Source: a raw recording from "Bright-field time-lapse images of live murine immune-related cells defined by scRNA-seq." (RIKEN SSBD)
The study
The depositors filmed single live mouse cells, isolated them with an automated cell picker and profiled them by single-cell RNA sequencing, which gave each cell its type. One set covers three cell lines (T cell, leukemia, hematopoietic progenitor), the other primary blood CD4+ T, CD8+ T and B cells.

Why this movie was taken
It is one of many recordings in a collection pairing bright-field movies with sequencing-defined cell types; it was not chosen for a particular event and may be uneventful. The cell was assigned to the leukemia line; the three lines were imaged as a mixture (inferred from the file name). Single panel, greyscale transmitted light, one focal plane, Nikon Ti2-E, 20x objective. There is no reporter; brightness is optical contrast and depends on focus. 30 frames, 1 min apart, 0 to 29 min. Field 32 x 32 µm, enlarged 4x from 100 x 100 px (0.08 µm per pixel as shown), fixed contrast, no frames dropped or averaged. The crop appears re-centred on the cell in each frame (inferred), so travel across the dish cannot be read. No treatment or control is recorded; medium, temperature and substrate are unknown.

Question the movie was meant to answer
No specific question is stated; what do the shape, outline and internal texture of this cell look like over 29 min, and do they change?

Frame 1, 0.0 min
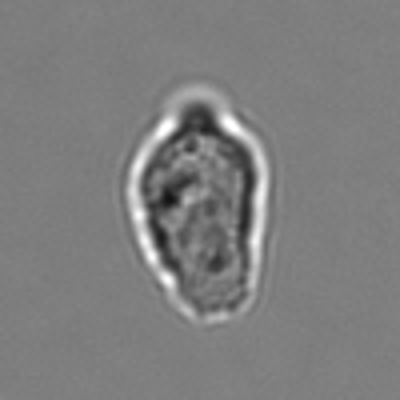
This is a single mouse leukemia cell, identified by its transcriptome. In a cell like this, an actomyosin cortex under the membrane sets the outline: actin polymerisation pushes the front out, while myosin II contraction squeezes the sides and rear. The nucleus usually fills much of the interior, with mitochondria, vesicles and granules in the remaining cytoplasm. Nothing is labelled or knowingly perturbed, so the movie probes only the cell's spontaneous shape changes and internal rearrangement over half an hour.

The cell is already polarised rather than resting as a sphere, at about 17 µm long and 10 µm wide. One end narrows through shoulders into a knob about 3 µm across, whose softer halo suggests that it sits at a different height from the body. The knob could be a uropod, the contractile tail of a migrating leukocyte, or a bleb or new protrusion. The opposite end is blunt, and its weaker rim suggests thinner, flatter cytoplasm, possibly a leading edge. Direction cannot be settled from one frame, particularly in a re-centred crop.

Dense bodies lie to one side of the mid-cell and toward the blunt end, probably organelle clusters or nuclear features; no nuclear boundary is clear. The continuous, refractile margin and lack of fragmentation suggest an intact, living cell.

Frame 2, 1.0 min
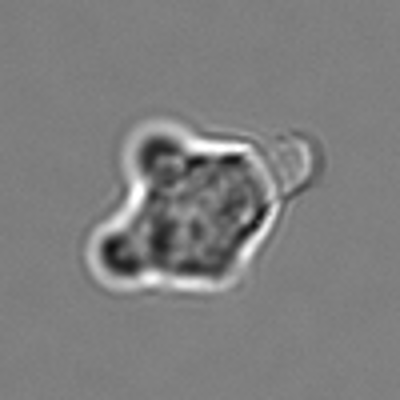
The cell crawls about 5 µm away from its knobbed end within a minute, judged against faint fixed features of the background. Its knobbed end is drawn forward by about 5 µm while the opposite margin advances about 3 µm, so the long axis shortens into an angular body about 12 µm across. The outlined area does not fall, because protrusions spread out as the body shortens. Remodelling this fast fits an active actomyosin cortex, though nothing here shows actin or myosin directly.

Two rounded lobes, each about 4 µm wide, lie toward the rear and one flank, with a concave margin between them. They have the dark interior and soft halo of the earlier knob, so they are probably thick or lifted off the focal plane. They could be blebs, where pressure pushes membrane out through a weak cortex, or thick pseudopods. On the other flank, the cell extends a faint flap about 4 µm long, which contains little dense material. It is probably a thin actin-driven lamella, although a fresh, organelle-poor bleb could look similar.

The dense bodies have rearranged and cannot be matched one to one. Travel toward the blunt end favours the earlier reading of the knob as a rear, although its single tip has not kept its form.

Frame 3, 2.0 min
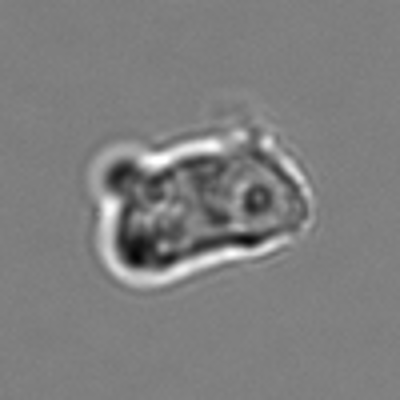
The cell keeps crawling, about 5 µm in this minute and turning toward the flap's side, as it re-elongates from an angular body to a wedge about 17 µm long. Its leading margin advances about 7 µm and its rear about 4 µm, so the shortening at 1 min was a step in locomotion rather than a loss of polarity. The tapered end leads, as in protrusion-led crawling.

At the thick trailing end, one lobe persists as a smaller knob. The other has merged into a broad, smooth shoulder and the concavity between them has gone, which fits a bleb or pseudopod being reabsorbed. A faint, out-of-focus projection rises from the flank near the tapered end, where the margin is interrupted. It covers the ground where the flap stood, so it is probably the flap's remnant, still attached or lifting away, while the body pushes out beside it.

A ring-shaped body about 2 µm across is now distinct in the tapered half. It could be a vacuole or macropinosome, a nucleolus, or a granule blurred into a ring by defocus.

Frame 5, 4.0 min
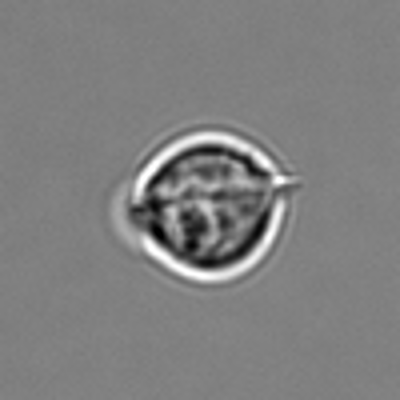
The cell first strengthens its polarity, then gathers itself up in its fastest advance so far. At 3 min it has crawled about 6 µm further and taken a hand-mirror shape about 19 µm long: the trailing end narrows into a tail, while the leading end broadens behind a faint, organelle-poor fan reaching about 3 to 4 µm ahead. That fan is probably an actin-driven lamella at the front.

By 4 min the cell has moved about 14 µm and rounded to about 12 µm. The rear is drawn forward by about 16 µm while the leading margin passes beyond the fan by about 9 µm, so the rounding is mainly the rear catching up, as myosin-driven rear contraction would produce, and not a pulling-in of both ends. The stronger refractile rim suggests a thicker body. A thin spike about 2 µm long stands on the forward side, over ground the cell had not reached at 3 min, so a filopodium is likelier than a retraction fibre unless the cell overshot between frames. A small soft lobe marks the trailing side.

The ring-shaped body became a larger, haloed oval at 3 min and is now unidentifiable, so its nature stays open. Mitotic rounding seems unlikely in a cell that travels this far as it rounds, but one frame cannot exclude it.

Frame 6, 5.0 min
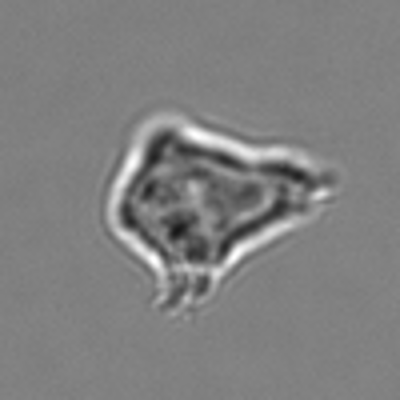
The cell breaks its round phase within a minute, advancing about 8 µm and spreading into a three-cornered body about 18 µm across, so the rounding at 4 min was transient and not entry into mitosis. Its outlined area grows by nearly a third and its refractile rim thins, suggesting that the cell has flattened as its cortex relaxed or it regained adhesion.

The cell now extends on both sides of its line of travel. On one side, which was smooth at 4 min, it puts out a new fringe about 5 µm wide and 4 µm long, streaked lengthwise and frayed at its edge. This looks like a ruffling, actin-rich lamella with folds or filopodia-like ribs rather than a smooth bleb; the sharp line at its base is probably where thick cell body meets thin sheet. Dense bodies lie just behind it.

On the other side is a second, tapering arm with a forked tip. It passes beside the ground the spike touched rather than over it, so it is more likely a separate protrusion than the spike refilled by cytoplasm. The trailing side now carries a soft-edged corner, perhaps the earlier lobe reshaped. With competing protrusions, the cell has no clear single front.

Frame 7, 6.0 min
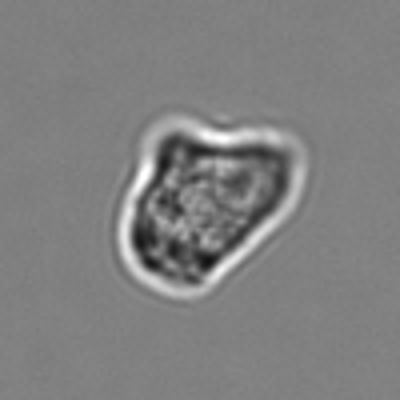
The cell stalls, its centre moving less than 1 µm, as it loses both competing protrusions and gathers into a compact, blunt-cornered body about 15 µm across. The tapering arm is pulled back by about 3 µm into a broad shoulder, so it did not become a lasting front. The frayed fringe has become a smooth, wide bulge with dense bodies close behind its margin. That margin lies beyond the fringe's base but short of its tip, so cytoplasm probably filled the base while the outer sheet withdrew. The continuous, broad refractile rim fits a thicker edge, probably from renewed cortical contraction or weaker adhesion. Two fronts pulling apart on either side of the line of travel may be why neither carried the body forward.

The trailing corner persists from 5 min, and the margin between it and the shoulder is now concave, so the cell has not fully rounded. The interior looks more finely granular, which could reflect organelles packed into a thicker body or a small focus shift. A dark oval with a pale border remains in the former arm half, possibly a vacuole or part of the nucleus.

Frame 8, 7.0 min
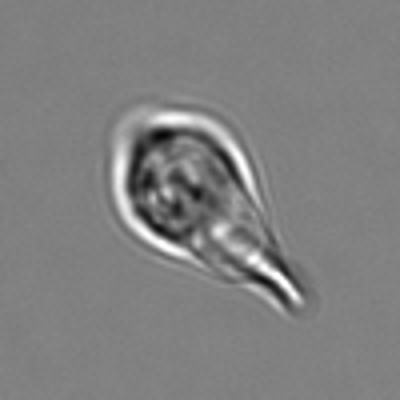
The cell polarises again within a minute, stretching from a compact body into a teardrop about 21 µm long. It rounds off its trailing end, removing the concave margin seen at 6 min, and draws the opposite side into a tail about 6 µm long and 2 to 3 µm wide. The trailing margin hardly moves, while the tail reaches about 9 µm over ground the cell had not covered, in the direction the cell was travelling before it stalled. It is therefore probably a narrow forward protrusion, not a uropod or a rear attachment stretched as the body pulls away, even though no thin lamella marks its tip.

The tail has a bright core and dark edges, the reverse of the body's contrast, so it probably lies at a different height and its tip may tilt out of focus. Dense bodies now crowd into the rounded end, probably with the nucleus, as if the cell body has not yet followed. The neck holds paler material and a few bright spots, possibly vesicles, and its weaker rim suggests thinner cytoplasm. The dark oval from 6 min cannot be followed.

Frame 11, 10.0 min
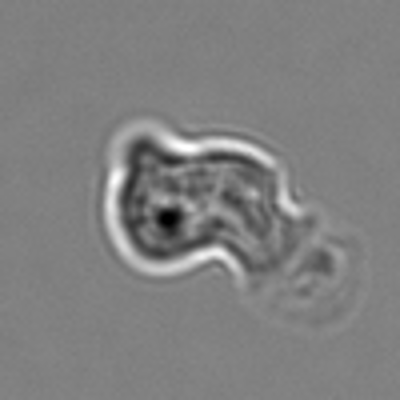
The cell makes two tries at a front on the same side without moving its rear. It first retracts its 7 min tail by about 7 µm, rounding to about 11 to 14 µm by 8 min while the trailing margin stays in place. A knob then forms at that trailing margin at 9 min, with a small, bright bump opposite. By 10 min a broad, faint fan about 8 to 9 µm long has opened on the bump's side, its largest thin extension so far. Lacking the body's refractile rim, the fan is probably a thin, actin-driven lamella with internal folds or ruffles; its rounded outline also allows a flattened bleb.

The fan spreads over much the same ground that the tail had reached, so the tail was a failed narrow protrusion and polarity did not reverse. The knob opposite may be a forming uropod. The cell's centre moves only about 2 µm per minute here, so extension is not yet carrying the body forward.

The body narrows toward the fan, perhaps as cytoplasm begins to flow in. A dense body about 2 µm across stays in the knob half, possibly a granule, vacuole or nuclear feature sharpened by focus.

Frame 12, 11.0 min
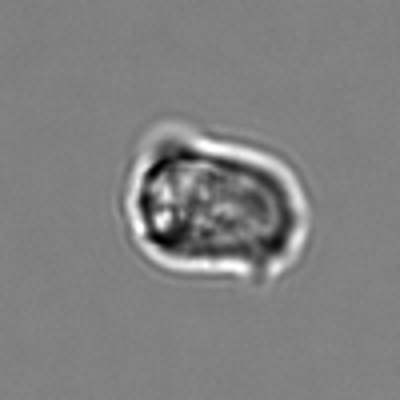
The cell gives up its largest thin extension within a minute, closing into a smooth oval about 14 by 10 µm. The trailing margin moves forward by about 4 µm and the leading edge falls back by about 1 µm, so the body flows over the near part of the fan's ground while the outer fan is withdrawn, perhaps as its actin network disassembles and the cortex contracts. The cell as a whole gains only about 2 µm. A continuous refractile rim now bounds most of that end, suggesting a thicker edge. Only a stub about 1.5 µm wide interrupts it, lying within the fan's former footprint, so it is probably a fan remnant still attached to the substrate, although a new protrusion is possible.

The knob persists at the trailing side but is fainter and broader. Lasting from 9 to 11 min, it has outlived the fan, which modestly supports a uropod, although a slowly resorbing bleb also fits.

Where the dense body lay, the knob half now shows bright spots beside a dark crescent. The same granule or vacuole could have shifted in height and reversed contrast, so this need not mean organelle loss or formation. A smoother region with a curved border at the opposite end may be part of the nucleus.

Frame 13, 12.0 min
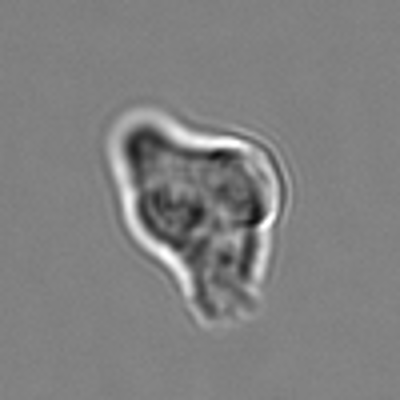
The cell starts moving again, advancing about 5 µm as it stretches from a smooth oval to about 18 µm and extends an arm about 5 µm wide and 7 µm long where the stub stood. The arm grows out over the very ground the stub touched, so the stub was more likely a foothold or new protrusion than a dying remnant. The arm's frayed, weakly rimmed tip and lengthwise streaks suggest thin, ruffling, actin-rich cytoplasm. A dense spot about 1 µm across lies within it, so organelles have probably begun to enter.

Opposite, the trailing knob has become a refractile corner continuous with the body. Its growth weakens the resorbing-bleb reading; with the cell now moving away from it, a uropod is more plausible and the arm is the likely front.

Beside the arm, the shoulder has gained a paler crescent between dense cytoplasm and outer margin, perhaps a shallow bleb or thin lamella. The bright spots are gone, replaced by a dark mottled patch, possibly the same organelles at another height.

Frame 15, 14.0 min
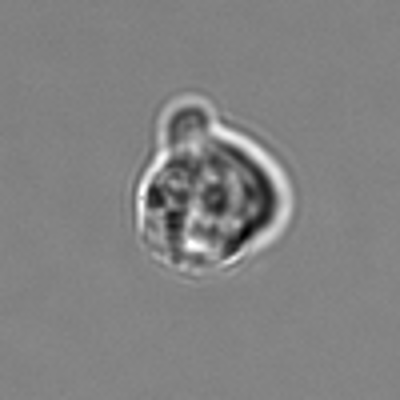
The cell accelerates through a cycle of extension and rear retraction, with its knob trailing throughout. By 13 min it has advanced about 7 µm and stretched to about 20 µm, and the frayed arm's ground lies inside a broad, smooth end, so cytoplasm has filled it. That end's soft, ringed halo suggests that it has lifted off the focal plane, as a thick pseudopod or large bleb would.

By 14 min the cell has moved a further 11 µm and shortened to a body about 12 µm across. The leading margin still advances by 5 µm or more, but the rear comes forward by about 14 µm, so the cell shortens because its rear is drawn up, probably by actomyosin contraction and release of rear adhesion, and not because the front failed to anchor. The knob, about 4 µm wide and joined by a neck, is carried along at the back rather than being absorbed. Its position behind a moving cell strengthens the uropod reading and makes a short-lived bleb less likely.

The forward side now has a thin, beaded rim, perhaps a low edge with small ruffles. Inside, a small dark ring, a dark barred streak and a bright patch stand out, possibly organelles or membrane folds sharpened by focus.

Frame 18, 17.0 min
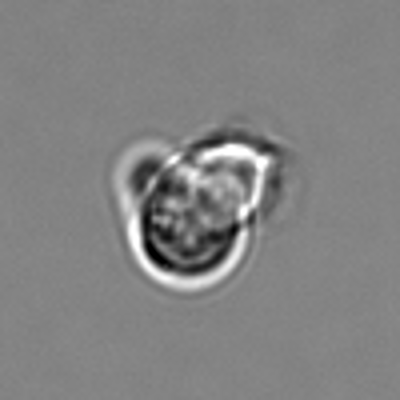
The cell completes another stretch-and-shorten step while crawling slowly, and remodels its trailing knob. At 15 min the front has advanced about 5 µm while the rear has moved only 1 µm, stretching the body to about 18 to 19 µm. The knob becomes a stub about 5 µm wide, over the same ground, with reversed contrast that suggests a change in height. By 16 min the rear has come forward by about 6 µm and the cell has shortened to about 14 µm, reducing the stub to a broad cap. This fits rear contraction.

By 17 min the cell has moved another 5 µm, with two projections. A soft, probably raised lobe trails, where the knob was. An angular edge with a bright inner line and dark border lies on the leading flank, perhaps a fold or a new lamella at another height. Neither can be traced surely to the old knob, but the rear stays on the same side, so the uropod reading holds for its position while its form is clearly pliable. A third margin is smooth and strongly refractile, consistent with a thick, contracted edge.

Coarse grains stay near one flank from 15 to 17 min, probably an organelle cluster. A paler round region about 4 to 5 µm across beneath the angular edge could be a vacuole or part of the nucleus.

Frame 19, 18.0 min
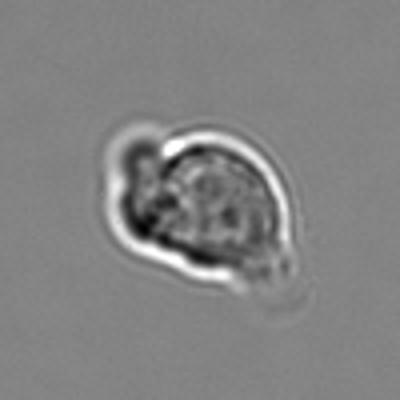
The cell lengthens again while crawling about 5 µm in the minute, stretching from a compact body to about 18 µm, with a faint fan reaching roughly 4 µm further at the leading end, opposite the lobe. The fan lacks a refractile rim and has dark spots at its base, so it is probably a thin, actin-driven lamella with small folds or entering organelles, although a low bleb is possible. The leading margin gains about 9 µm and the rear about 4 µm, as expected when protrusion runs ahead of rear retraction.

The angular edge has given way to a smooth, strongly refractile arc, suggesting that the fold or lamella there was absorbed as the cortex tightened. The soft lobe has instead broadened and now holds pale, mottled material, so cytoplasm has probably entered it. A notch still separates one side from the body. With dense grains gathered near its base, the fan opposite and the cell moving away from it, it is probably the uropod.

The rounded half now shows a finely textured region with a dark spot about 1.5 µm across, possibly nucleus and nucleolus.

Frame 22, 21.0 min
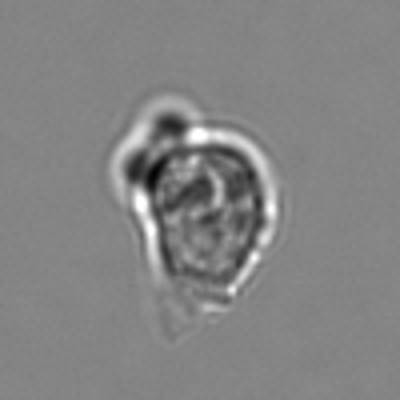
The cell crawls steadily along one axis, about 5 to 6 µm per minute, with a thick lobe behind and thin extensions in front. By 19 min the faint fan is replaced by a tapering, rimmed end with internal texture, so cytoplasm has probably filled it. At 20 min a larger, rimless fan opens there, taking the cell to about 25 µm, its longest so far. This repeated sheet-then-filling, in the direction of travel, is the behaviour of an actin-driven front.

By 21 min the cell has shortened to a body about 13 µm long, chiefly because its rear came forward by about 8 µm, leaving a thin, pointed flap at the forward end, to one side of the line of travel, that may be a remnant of the fan or a new lamella. The lobe became a peak, then two soft lobes, probably as contraction pushed cytoplasm into them. Its position is that of a uropod, though its form is pliable.

A flank spike about 3 µm long appears only at 19 min, probably a failed protrusion or retraction fibre. Coarse grains stay in the lobed half through 20 min, when a waist separates them from the front; the pale curved band at 21 min may be a nuclear edge or membrane fold.

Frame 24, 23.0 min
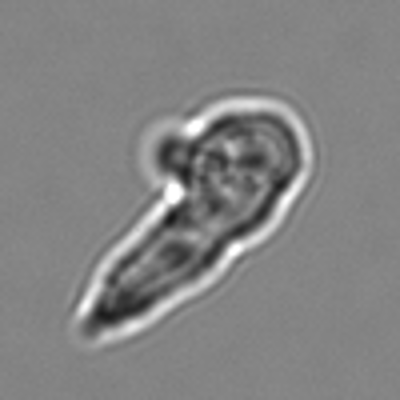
The cell turns by about 70°, toward the side of its pointed flap, then sends a thick arm along the new course. By 22 min it has moved about 10 µm, lost the flap and merged the two soft lobes into one broad shoulder, leaving a compact body about 12 by 15 µm. A faint fringe on the flank it is leaving may be a remnant still attached to the substrate. By 23 min it is about 25 µm long, with a tapering arm about 13 µm long, while its centre moves only 2 µm.

The arm's continuous refractile rim and its dark oval and lengthwise streaks suggest that organelle-bearing cytoplasm already fills it. The arm covers new ground ahead while the trailing margin hardly moves, so it is a forward pseudopod driven by actin and cortical pressure, or a thin sheet that opened and filled between frames, and not a stretched rear attachment.

A single soft lobe about 4 µm wide now projects from the flank beside the arm's base, not from the end opposite it. It may be the old rear, not yet realigned after the turn, or a bleb or side protrusion.

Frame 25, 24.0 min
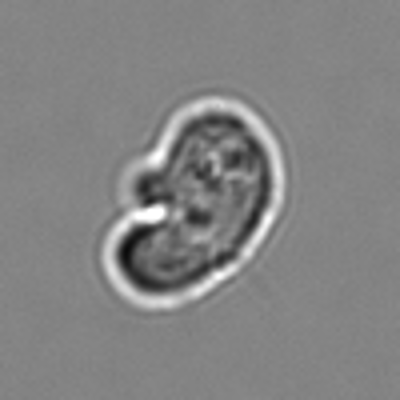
The cell body flows into its arm, shortening from about 25 to 17 µm within a minute while its centre moves about 5 µm forward. The rear comes up by about 7 µm, whereas the arm's forward margin moves only about 1 µm. The arm therefore held its ground and swelled into a broad, blunt lobe about 7 µm wide, with a smooth, refractile margin that suggests it is now thicker. This fits an anchored front with contraction at the rear, rather than an arm being pulled back.

The soft side lobe persists beside the arm's base, now separated from the arm by a deep cleft that gives the cell a kidney shape. Surviving this contraction makes a brief bleb somewhat less likely, although a new one at the same site could look identical. The cleft may be a locally contracted cortex or simply a fold between two swollen lobes.

A dark body about 2 µm wide lies just inside the cleft. It may be the arm's dark oval now nearer the body, but the match is uncertain.

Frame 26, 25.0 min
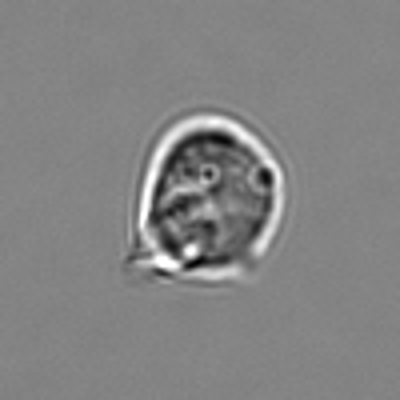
The cell finishes moving into its arm, advancing about 7 µm and gathering into a compact body about 11 by 13 µm. The rear comes forward by about 9 µm and the leading margin by about 6 µm, so the arm was overrun by the body rather than drawn in by cortical tension. The side lobe and deep cleft disappear as well. The lobe was seen for about two minutes, which suits a bleb or side protrusion; in other cells blebs retract over 1 to 2 min [PMC4632591].

On the leading side, the cell now has a flattened edge with an uneven, broken rim and a thin, pointed flap about 3 µm long at one corner. Both lie on ground beyond the arm's earlier reach, so a new ruffling lamella is more likely than a remnant left attached, although a folded membrane from the swollen arm is possible. The rest of the margin is smooth and strongly refractile, consistent with a thick, rounded edge.

A dark-centred ring about 1.5 to 2 µm across and a dark, pale-bordered body against the opposite margin are now distinct, possibly vacuoles or granules brought into focus. Neither can be matched to the dark body at the cleft.

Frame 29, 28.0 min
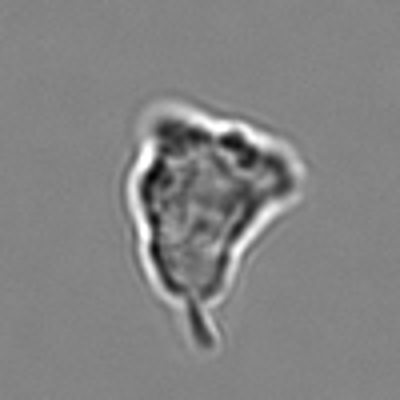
The cell turns back toward its earlier course and slows, then draws out two unlike extensions. By 26 min it has moved about 5 µm as a wedge about 17 µm long, narrowing toward a faint fringe that suggests thin, actin-rich cytoplasm. By 27 min that narrow end has withdrawn, while a flank has advanced by about 5 µm with a frayed, beaded edge that may be ruffling, so the cell becomes an oval by swapping fronts rather than by simple contraction. A soft lobe marks the former blunt end, on the trailing side.

By 28 min the frayed flank has become a thick corner, probably filled by cytoplasm. From a margin that was smooth at 27 min, the narrowing body extends a tail about 4 µm long and just over 1 µm wide. The tail crosses ground the cell had not covered, so it is more likely a slender new protrusion than a stretched rear attachment. With two protrusions on different sides, the cell's centre moves only about 2 µm.

Dense bodies stay near the lobed, broad end from 26 to 28 min, so some internal asymmetry outlasts the outline changes. The ring is possibly still present at 26 min, then is lost among them.

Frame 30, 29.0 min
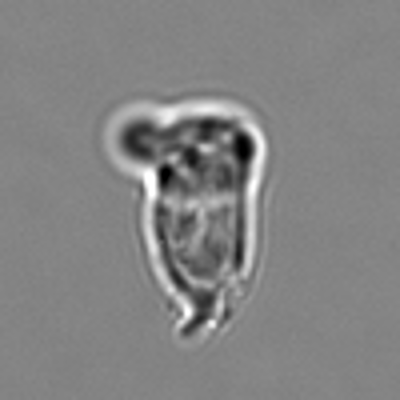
The cell moves off again, about 7 µm in the minute, and narrows from a wedge to a column about 10 µm wide and 19 µm long. It travels toward the thick flank corner, whose ground now lies inside the body, so the cell flowed into that corner rather than drawing it in. The soft corner at the trailing side bulges into a rounded lobe about 4 µm wide, perhaps inflated as a bleb by pressure from the contracting rear.

The slender tail is gone, and the cell has a broader, forked and frayed extension about 5 µm away over the substrate. It is probably a new ruffling protrusion or a group of retraction fibres rather than the tail simply widened.

A pale band now separates dense bodies near the lobe from a finely textured oval, about 5 by 7 µm, toward the frayed end. The oval may be the nucleus. In migrating T cells the microtubule-organising centre lies behind the nucleus, in the uropod [PMC2808253], and endocytic vesicles gather in the uropod of leukemic B cells [PMC9763939], so this order fits the lobed end as the rear, as the travel does.

Over 29 min the cell crawls about 115 µm from its starting point without dividing or visibly fragmenting, and never keeps one stable shape.

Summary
This leukemia cell crawls without any known stimulus, changing shape at every step. Although the view follows the cell, faint fixed features of the background show it travelling about 115 µm in 29 min along a path of about 146 µm, a mean of 5 µm per minute. It moves at about 7 µm/min to 5 min, stalls from 5 to 11 min (about 5 µm in all), advances steadily to 21 min, turns by about 70° at 22 min and turns back after 25 min. Actin-driven protrusion probably extends the front, while myosin-driven contraction and release of adhesion bring up the rear; neither molecule is labelled.

Stretched and compact forms are phases of this crawling. In most shortenings (1, 4, 14, 16, 21, 24, 25 min) the rear comes forward while the front holds or still advances. Real retractions of a front are seen at 6, 8 and partly 11 min, during the stall. Thin, rimless or frayed sheets (3, 10, 12, 18, 20 min) open in front and are probably actin-rich lamellae, some later filled by cytoplasm. A soft lobe, knob or corner lies behind the direction of travel in nearly all the frames where direction can be read, so the rear is persistent although its form is not. The exceptions follow the turn: the lobe sits on a flank at 23–24 min and is absent at 25 min. The cell neither divides nor visibly fragments.

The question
The movie clearly answers whether outline changes: it does, often within a minute. The cell is wedge-like at 0 min, round at 4 min, armed at 12 min, elongated at 23 min and columnar at 29 min. Its outlined area ranges from about 130 µm² when compact (16 min) to 220 µm² when stretched (23 min). A strong refractile rim bounds most of the cell but fades at thin protrusions and softens around lobes.

It answers internal texture only partly. Dense bodies, rings and pale regions rearrange, but few can be followed because one focal plane and one-minute gaps mix real movement with height changes. A nucleus-like oval is clearest at 29 min. Front and rear can be assigned from travel. Slow passive drift is not fully excluded, but the cell stalls, turns with its protrusions and moves where they point. One cell cannot define its line.

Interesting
1. The cell shortens about every 2–5 min as its rear catches up. This could reflect a recurring contractile cycle, such as RhoA–myosin feedback, or irregular release of rear adhesion. I am confident of the rear catch-up but see no regular period, and one-minute sampling would miss faster cycles. Imaging every 2–5 s with a myosin or RhoA reporter would test it; ROCK inhibition should leave the rear stuck, as it appears to do in leukemic B cells [PMC9763939].

2. The stall from 5 to 11 min begins with two protrusions splayed on either side of the line of travel, and ends when an arm grows from the ground of a failed fan. Competition between fronts, or loss of adhesion under them, could halt the body. I am confident of the stall and unsure of the cause. F-actin and adhesion reporters would separate the two.

3. Dense bodies lie mostly in the trailing, lobed half at 18 and 26–29 min, behind a nucleus-like oval at 29 min, as organelles do in migrating lymphocytes [PMC2808253]. Internal polarity may therefore outlast the outline changes and hold the rear in place. I am tentative because organelles cannot be tracked. Nuclear, lysosomal and centrosomal dyes imaged in 3D through a turn would show whether the organelles or the protrusions reorient first.

